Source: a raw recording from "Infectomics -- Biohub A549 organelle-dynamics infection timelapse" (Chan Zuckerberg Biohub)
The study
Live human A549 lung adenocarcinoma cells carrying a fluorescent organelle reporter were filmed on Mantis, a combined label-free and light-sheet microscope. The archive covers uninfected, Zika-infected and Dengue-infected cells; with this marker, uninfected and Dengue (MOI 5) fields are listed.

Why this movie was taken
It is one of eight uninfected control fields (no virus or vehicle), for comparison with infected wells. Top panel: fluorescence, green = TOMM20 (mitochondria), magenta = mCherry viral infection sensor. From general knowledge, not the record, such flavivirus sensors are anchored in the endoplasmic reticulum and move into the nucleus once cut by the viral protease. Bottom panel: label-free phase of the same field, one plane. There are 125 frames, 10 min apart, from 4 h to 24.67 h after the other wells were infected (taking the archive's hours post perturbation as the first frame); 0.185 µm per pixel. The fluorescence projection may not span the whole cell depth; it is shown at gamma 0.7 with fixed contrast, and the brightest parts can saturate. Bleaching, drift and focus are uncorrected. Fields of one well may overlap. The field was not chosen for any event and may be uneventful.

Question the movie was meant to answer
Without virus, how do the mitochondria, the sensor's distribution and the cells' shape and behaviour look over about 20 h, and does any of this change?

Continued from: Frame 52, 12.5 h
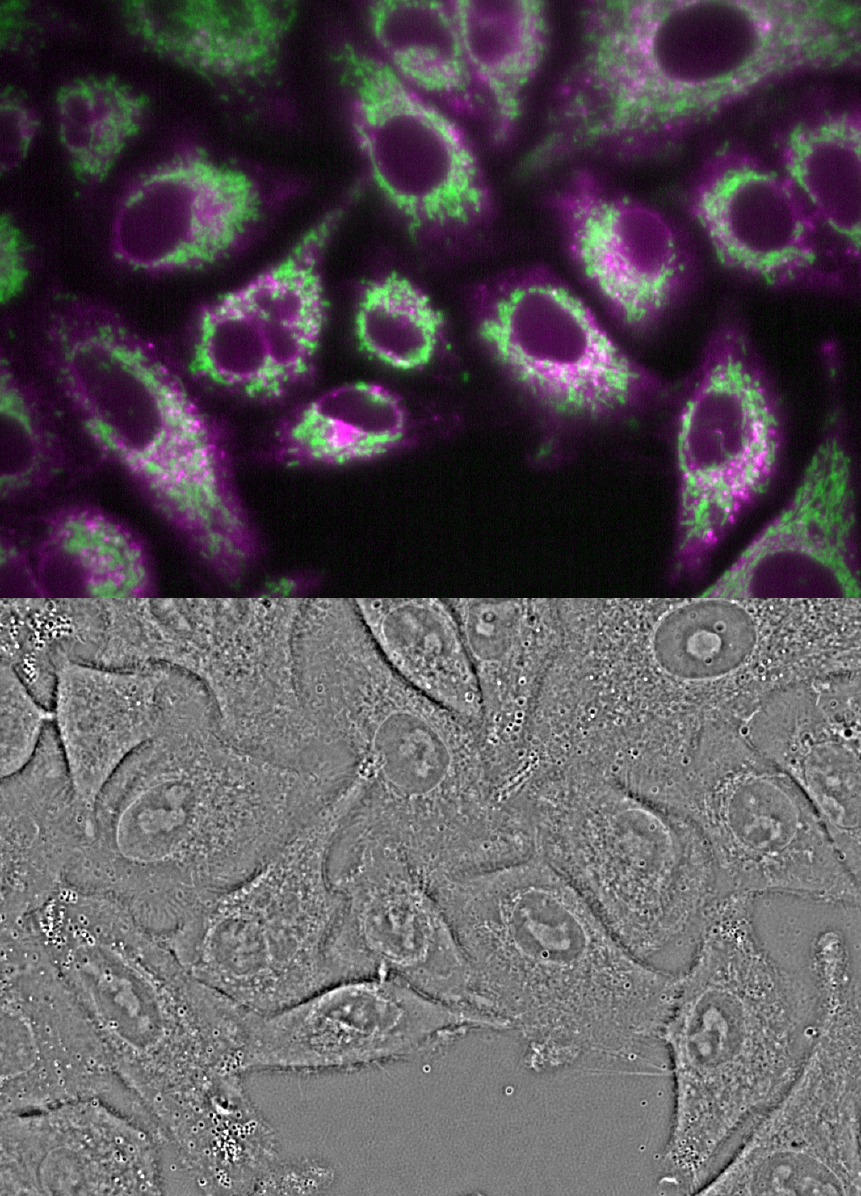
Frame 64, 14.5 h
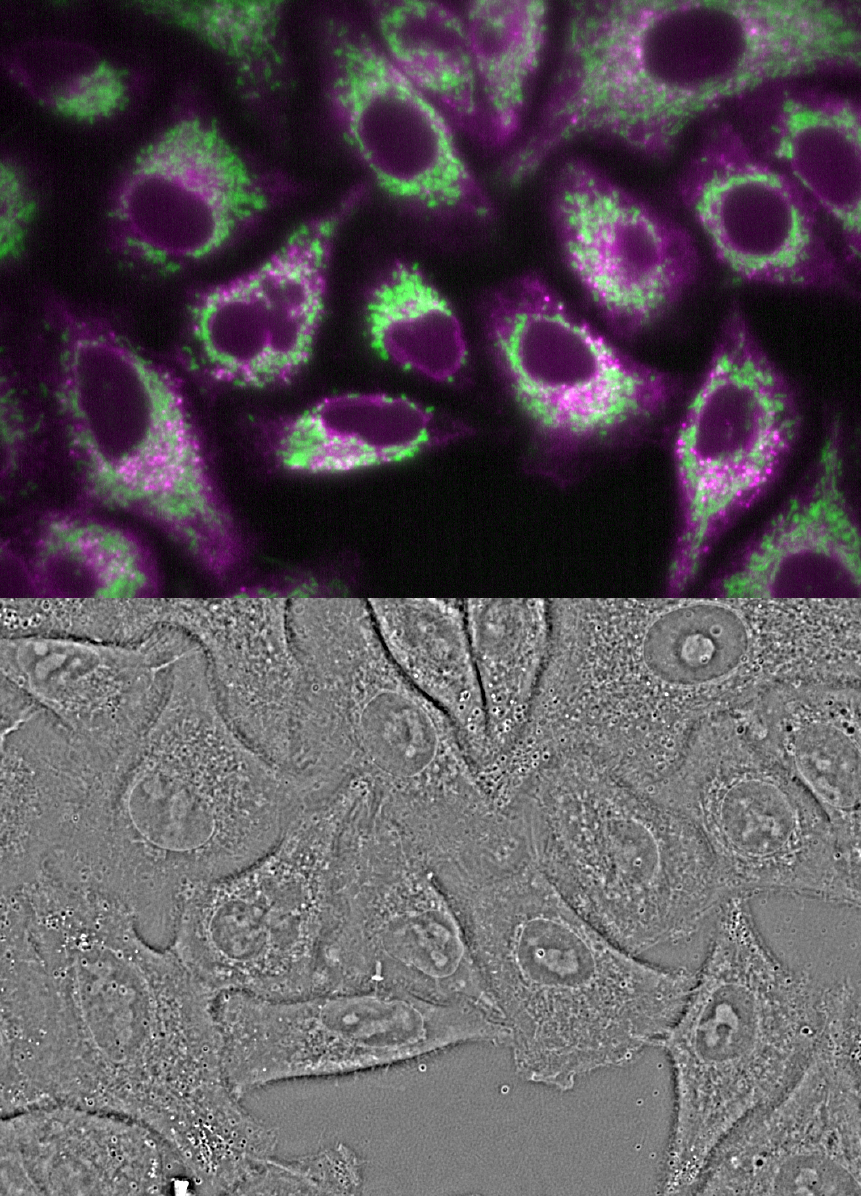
The newest daughters are rebuilding interphase polarity, each in its own direction. In the upper one, mitochondria ring the nucleus at 12.5 h but gather into a cap on the side facing away from its sister by about 13.5 h, and the nucleus is pressed toward the opposite margin and indented there by 14.2 h. The centrosome and microtubules probably organise the cap. In the lower one, mitochondria stay on the free-substrate side, while the compact sensor mass flattens along the nucleus and disperses by about 13.5 h, repeating ER or Golgi spreading after the first division. Both nuclei enlarge, probably through import, decondensation and flattening. A bright speck persists between the sisters, so abscission remains unproven.

The upper-left daughter loses its visible bridge and elongates, with mitochondria collecting beside its nucleus. The cell above the bare substrate turns its ruffling edge into a broad lamella that sensor enters faintly and mitochondria barely enter, so protrusion leads organelle transport. No new division or sustained nuclear sensor gain appears.

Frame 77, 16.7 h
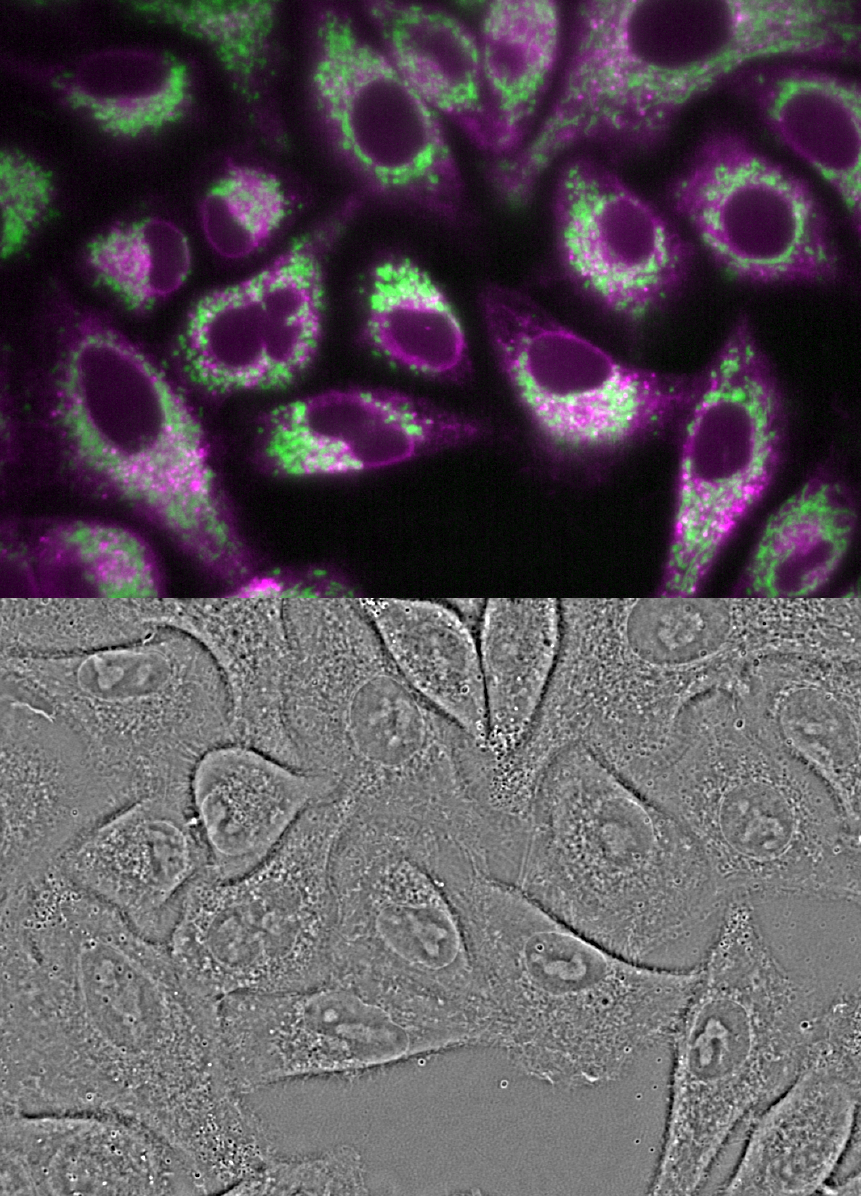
Another cell completes mitosis: the left-hand cell, above its lobed-nucleus neighbour. By 15.7 h it has pulled into a tense polygon while sensor and mitochondria crowd in on its nucleus, so the envelope is probably breaking down. By 15.8 h it is round, with granular mitochondria around dark, probably chromosome-filled gaps. Two blebbing daughters are separate by 16.2 h and show smooth nuclei by 16.7 h. In both, sensor and mitochondria mass away from the sister, again consistent with the old pole organising ER or Golgi. The lower-right edge cell admits sensor to its nuclear area at 16.0 h, rounds by 16.2 h, and leaves a respreading body with a small re-formed nucleus by 16.7 h; this is a probable division, its sister presumably outside the field.

The left daughter of the first division gathers its mitochondria beneath its nucleus, toward bare substrate, as its opposite side thins to a sensor-filled point, so its polarity has sharpened. The spindle cell beside it stays elongated. The lobed nucleus keeps its cleft throughout, so notching alone does not predict mitosis.

The upper 12 h daughter's nuclear sensor signal looks slightly stronger around 16.3 h, but the weak, rim-weighted signal gives little evidence of nuclear entry.

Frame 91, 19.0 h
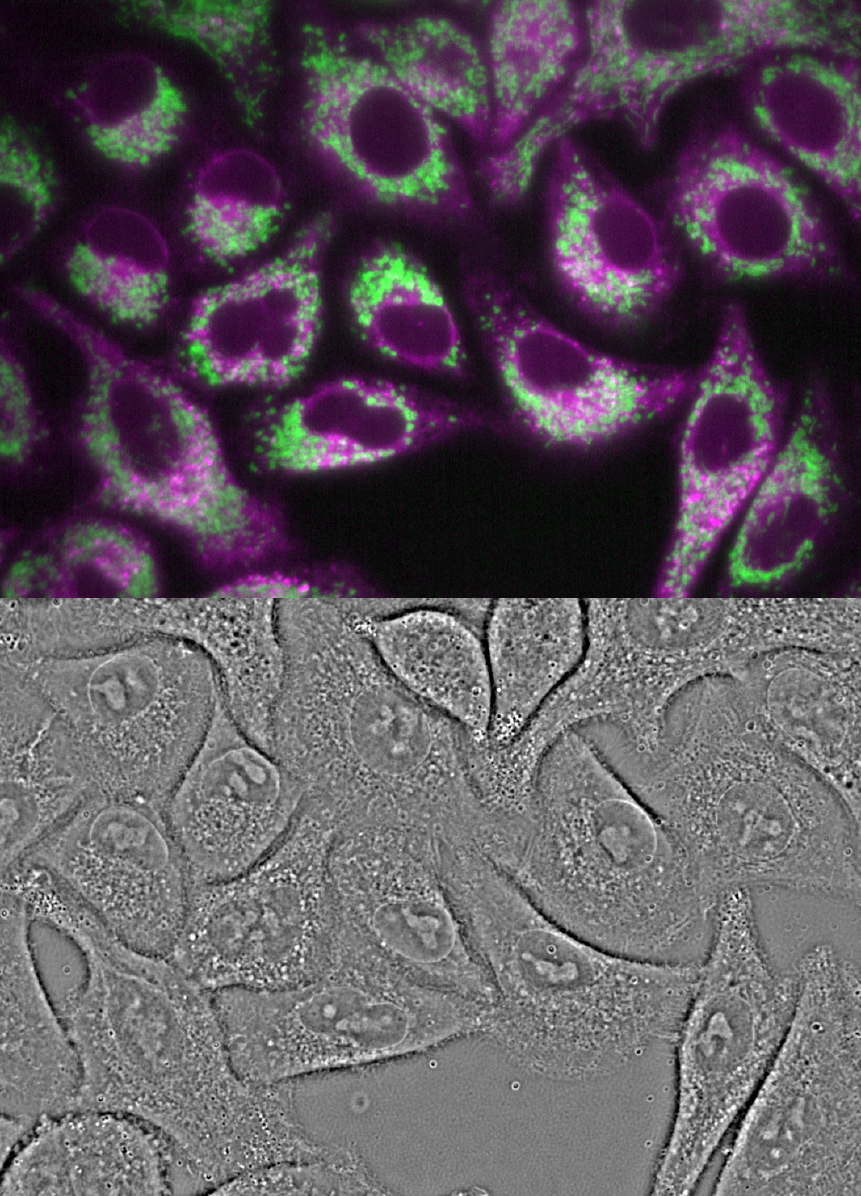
The 16 h daughters have respread and are repolarising, while a cell at the field's left edge probably divides. That cell rounds on retraction fibres at 18.5 h, baring a wide strip of substrate, and by 19.0 h a flattened body rich in mitochondria is spreading back; little of it is in view, so sisters cannot be confirmed.

Both 16 h daughters flatten by about 17.5 h and their nuclei enlarge. Mitochondria and sensor still face away from the sister at 17.0 h, then swing gradually until both caps lie on the same side, toward the lobed-nucleus neighbour, by about 19.0 h. The pole-inherited layout has therefore been replaced, probably as centrosome and nucleus reposition in the new cell shape.

Migration continues around them. The large lower-left cell pushes its front toward bare substrate and draws its rear into a long, sensor-rich tail with few mitochondria, beside the gap left by its rounding neighbour. The broad upper-right cell withdraws its process, exposing substrate; the adjacent cell's nucleus lies against that free edge, with mitochondria massed behind it. The lower-right edge cell flattens and elongates.

The new daughters' nuclei keep a weak, rim-outlined sensor signal, and the upper 12 h daughter shows no progressive rise, favouring baseline over nuclear entry.

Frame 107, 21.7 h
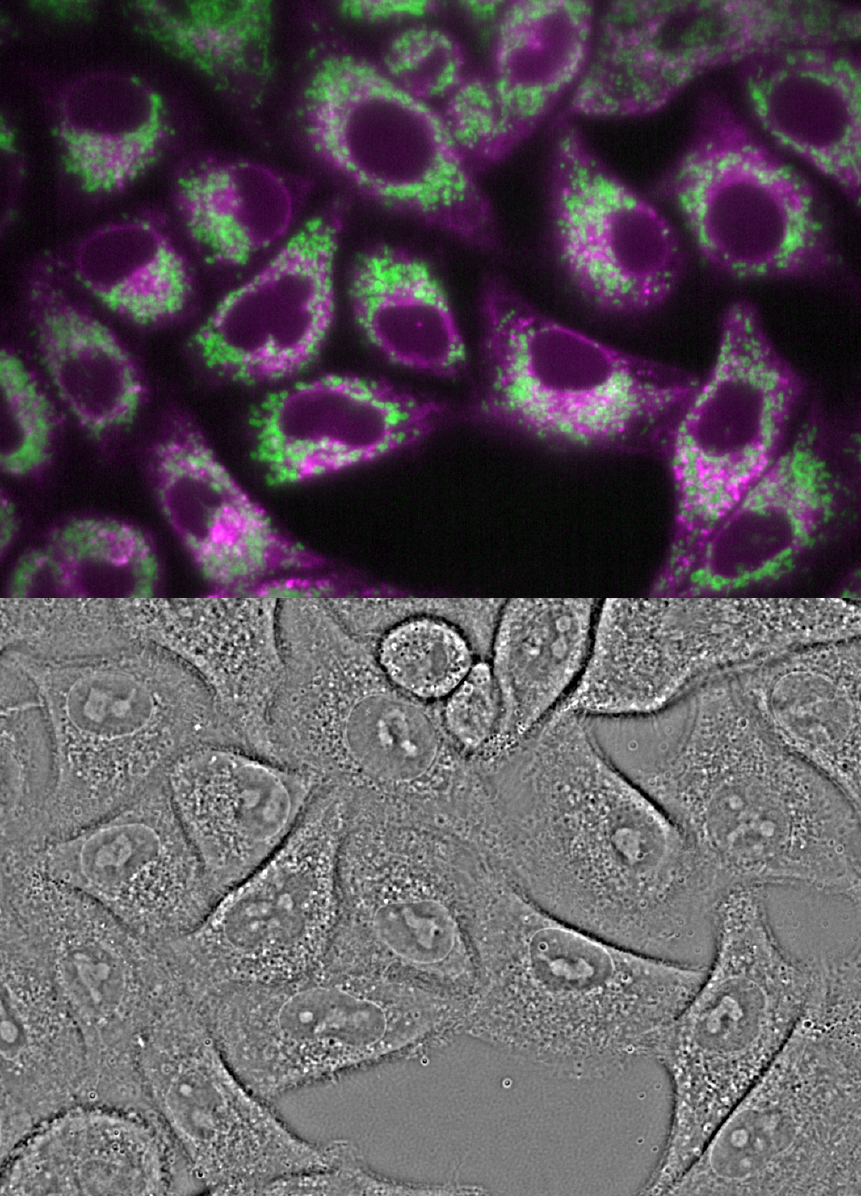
The large lower-left cell has divided quickly, so the control is still proliferating. At 19.8 h it is broadly spread around an intact, mitochondria-free nucleus; by 20.3 h two retracted, elongated daughters lie apart, so envelope breakdown, segregation and cleavage fit within about 30 minutes. Both flatten around small re-formed nuclei by 20.8 h. The lower one builds a dense sensor mass on the side away from its sister, again consistent with ER or Golgi gathering around the old pole; the upper one has a more even ring. This mass borders the nucleus and is not nuclear entry.

At the top, a tapered cell rounds by 19.8 h and becomes two unequal bodies by 20.3 h, still compact at 21.7 h. Such delay contrasts with earlier respreading, so crowded or faulty division is possible, as is fragmentation or detachment. The broad upper-right cell draws in its margins at 21.5-21.7 h while mitochondria cross its formerly clear nuclear area, so it is probably in mitosis too.

The shared polarity of the 16 h daughters was temporary: the right one's cap swings beside its nucleus, toward its sister, around 20.3 h as its body contracts, then stays there. Interphase nuclei show no sustained sensor gain.

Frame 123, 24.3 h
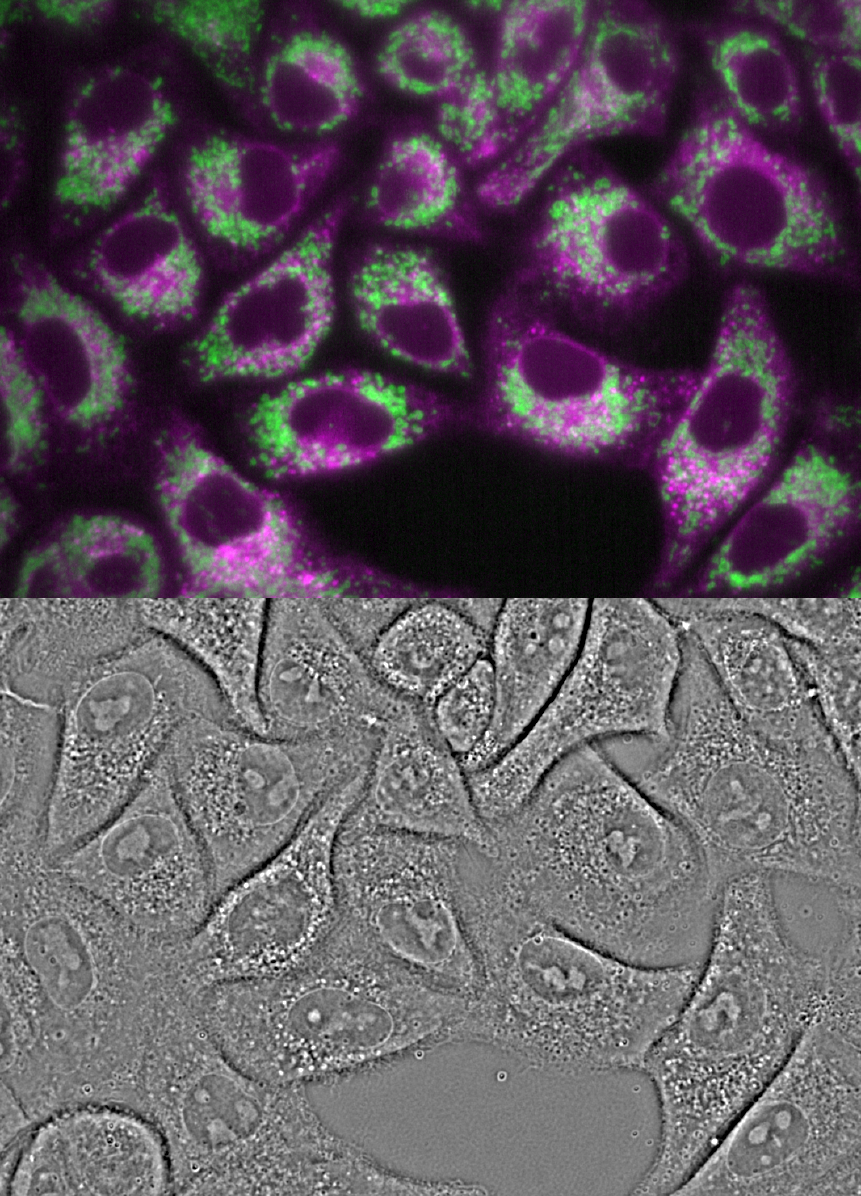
The control is still proliferating near the end of the film. The broad upper-right cell, already contracted, is split into two bodies by 21.8 h. The nearer one surrounds a small re-formed nucleus by 22.2 h, with a bright, probably midbody, speck on the side of its sister at the field's upper edge; it keeps a long process between neighbours in which mitochondria align, probably along microtubules. The large cell between the compact top pair and the lobed-nucleus cell has a mitochondria-free nucleus at 23.0 h, loses that clear outline by 23.2 h, is round at 23.5 h with mitochondria ringing a dark, probably chromosome-filled centre, and is two separating daughters by 23.7 h. Both are flattened around small re-formed nuclei by 24.3 h. The upper-right edge cell also divides, rounding by 23.2 h and leaving a blebbing pair at 23.5 h that respreads.

The unequal top bodies now flatten slowly. The larger shows a nucleus ringed by mitochondria by 24.3 h, which favours delayed respreading over detachment, although the smaller one's fate remains unclear.

The lower-left daughter's sensor mass loosens. Sensor overlying the bottom-centre cell's nucleus is probably ER against or above it. Without virus, cell shape, polarity and division keep changing, but interphase nuclei show no sustained sensor gain.

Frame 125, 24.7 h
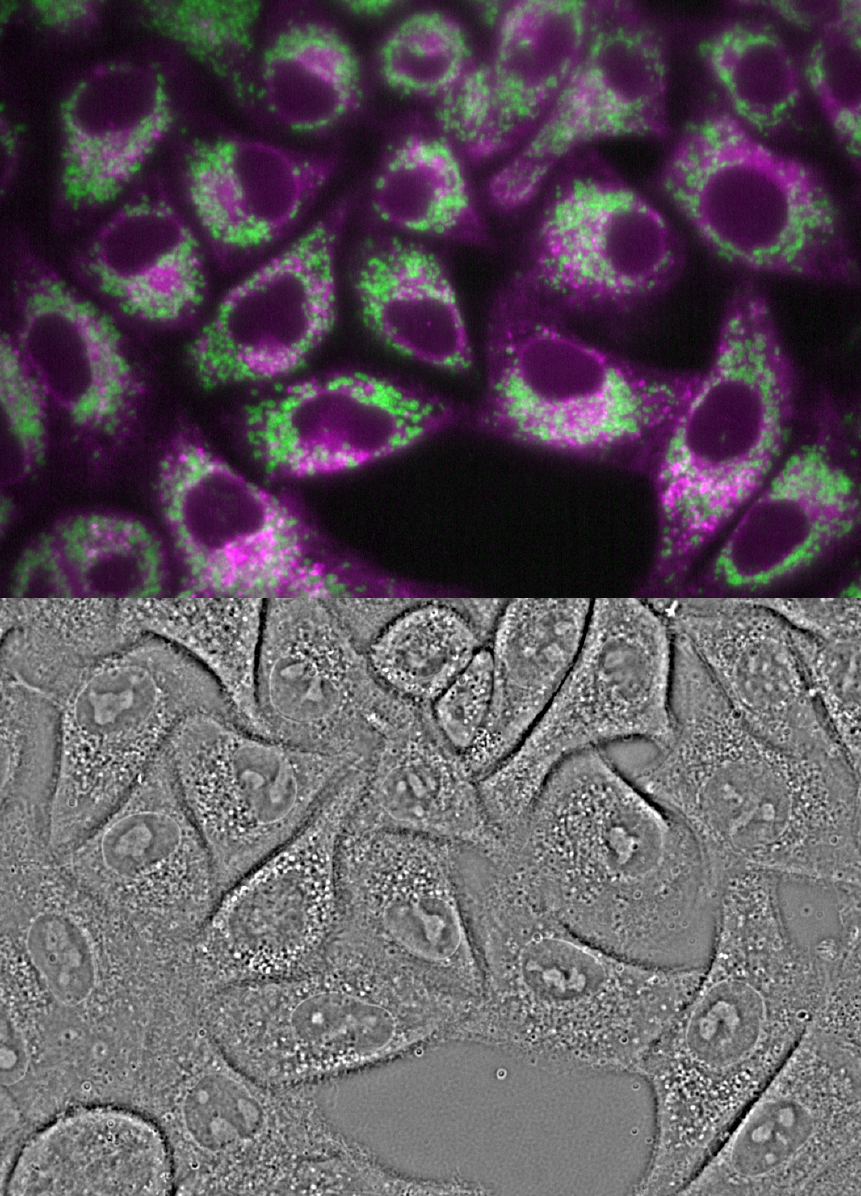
Interphase repositioning fills the last 20 minutes, with no new division completed. The small cell below the compact top pair, probably one of the 23.8 h daughters, clears the sensor haze over its nucleus by 24.5 h, while mitochondria gather into a cap along one side. Such quick clearing favours ER lying over the nucleus, or a focal change, rather than cleaved sensor. Sensor over the bottom-centre nucleus persists, but remains continuous with the mass beside it. The larger top body keeps its ringed nucleus, while the smaller stays compact and unresolved.

TOMM20 often outlines short grains and small rings in the central cells, less tubular than in the early notes. The outer-membrane label can resolve rounded mitochondria as hollow profiles; fragmentation or swelling from crowding or prolonged imaging is possible, but this marker cannot show function.

The control ends still mobile, recently proliferating and more crowded, with nuclear sensor still weak: shape and organelle polarity vary widely without virus.

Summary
Uninfected A549 cells spent the film alternating between crawling and dividing. Fronts probably advance by actin-driven protrusion while rear adhesions release. The central cell lost its tail soon after 4.0 h, the left-hand cell by 9.2 h, and the spindle cell repeatedly switched direction. TOMM20-labelled mitochondria usually followed new polarity as caps, probably on microtubules.

At least eight divisions occurred, around 6.5, 12 (two), 16, 20, 21.8 and 23.5–24 h (two), with other probable ones near 16, 18.5 and 20 h. Where the sequence was resolved, sensor and mitochondria entered the nuclear area, which suggests envelope breakdown. The daughters then re-formed clear nuclei, usually within about an hour, and respread. Several gathered sensor on the side away from the sister, then dispersed it.

By 24.7 h the cells were more crowded and had filled much of the bare substrate. Their mitochondria, more tubular until about 12.5 h, were often short grains or rings.

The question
The movie answers this largely. Cell shape, direction and organelle placement change continually without virus, and division continues (7.5, 12.5 and 19.0 h show recent or older daughters). Sensor stays mainly cytoplasmic: in sampled interphase nuclei its level was typically 0.3–0.5 of the surrounding cytoplasm and never above about 0.65 from 4.0 to 24.0 h, with no sustained gain, the clearest result. In two Dengue fields of this dataset the same ratio passed 1 in most nuclei by about 9 h, so the control baseline is well separated. Mitosis briefly mixes sensor with nuclear contents, and overlying ER can mimic nuclear entry, as may be the case in the bottom-centre cell at 24.7 h.

Mitochondria do change: TOMM20 segments shorten, their length-to-width ratio falling from about 2.5 to 2.2 while image sharpness does not fall, so defocus alone is an unlikely cause. Two other uninfected fields, one from another well, shorten similarly. Projection depth remains uncontrolled and TOMM20 does not report function. One field cannot give division rates.

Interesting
1. Granular mitochondria late in the film coincide with more perinuclear granules in phase (compare 12.5 with 19.0 and 24.7 h). Crowding, nutrient depletion or light stress could cause fission and build up lipid droplets, lysosomes or lamellar bodies; A549 cells kept dense for days to weeks respire less (PMC13116223), though that is a far longer time. I am fairly sure of the trend and unsure of the cause. Lipid-droplet and lysosome dyes, a membrane-potential dye, medium changes and unimaged wells would test it.

2. Daughters often start with sensor masses facing away from each other, but the 16 h pair's caps lay on the same side by 19.0 h. Neighbour contacts may override polarity inherited from the spindle poles. I am fairly sure of the pattern, less of the mechanism. Centrosome, ER and Golgi markers, with daughters confined on micropatterns, would test it.

3. The top cell's unequal products stayed compact for hours, and the smaller is still compact at 24.7 h. Asymmetric or faulty division under crowding is possible, but a fragment is not excluded, so confidence is low. A chromatin label and three-dimensional imaging at several densities would decide.

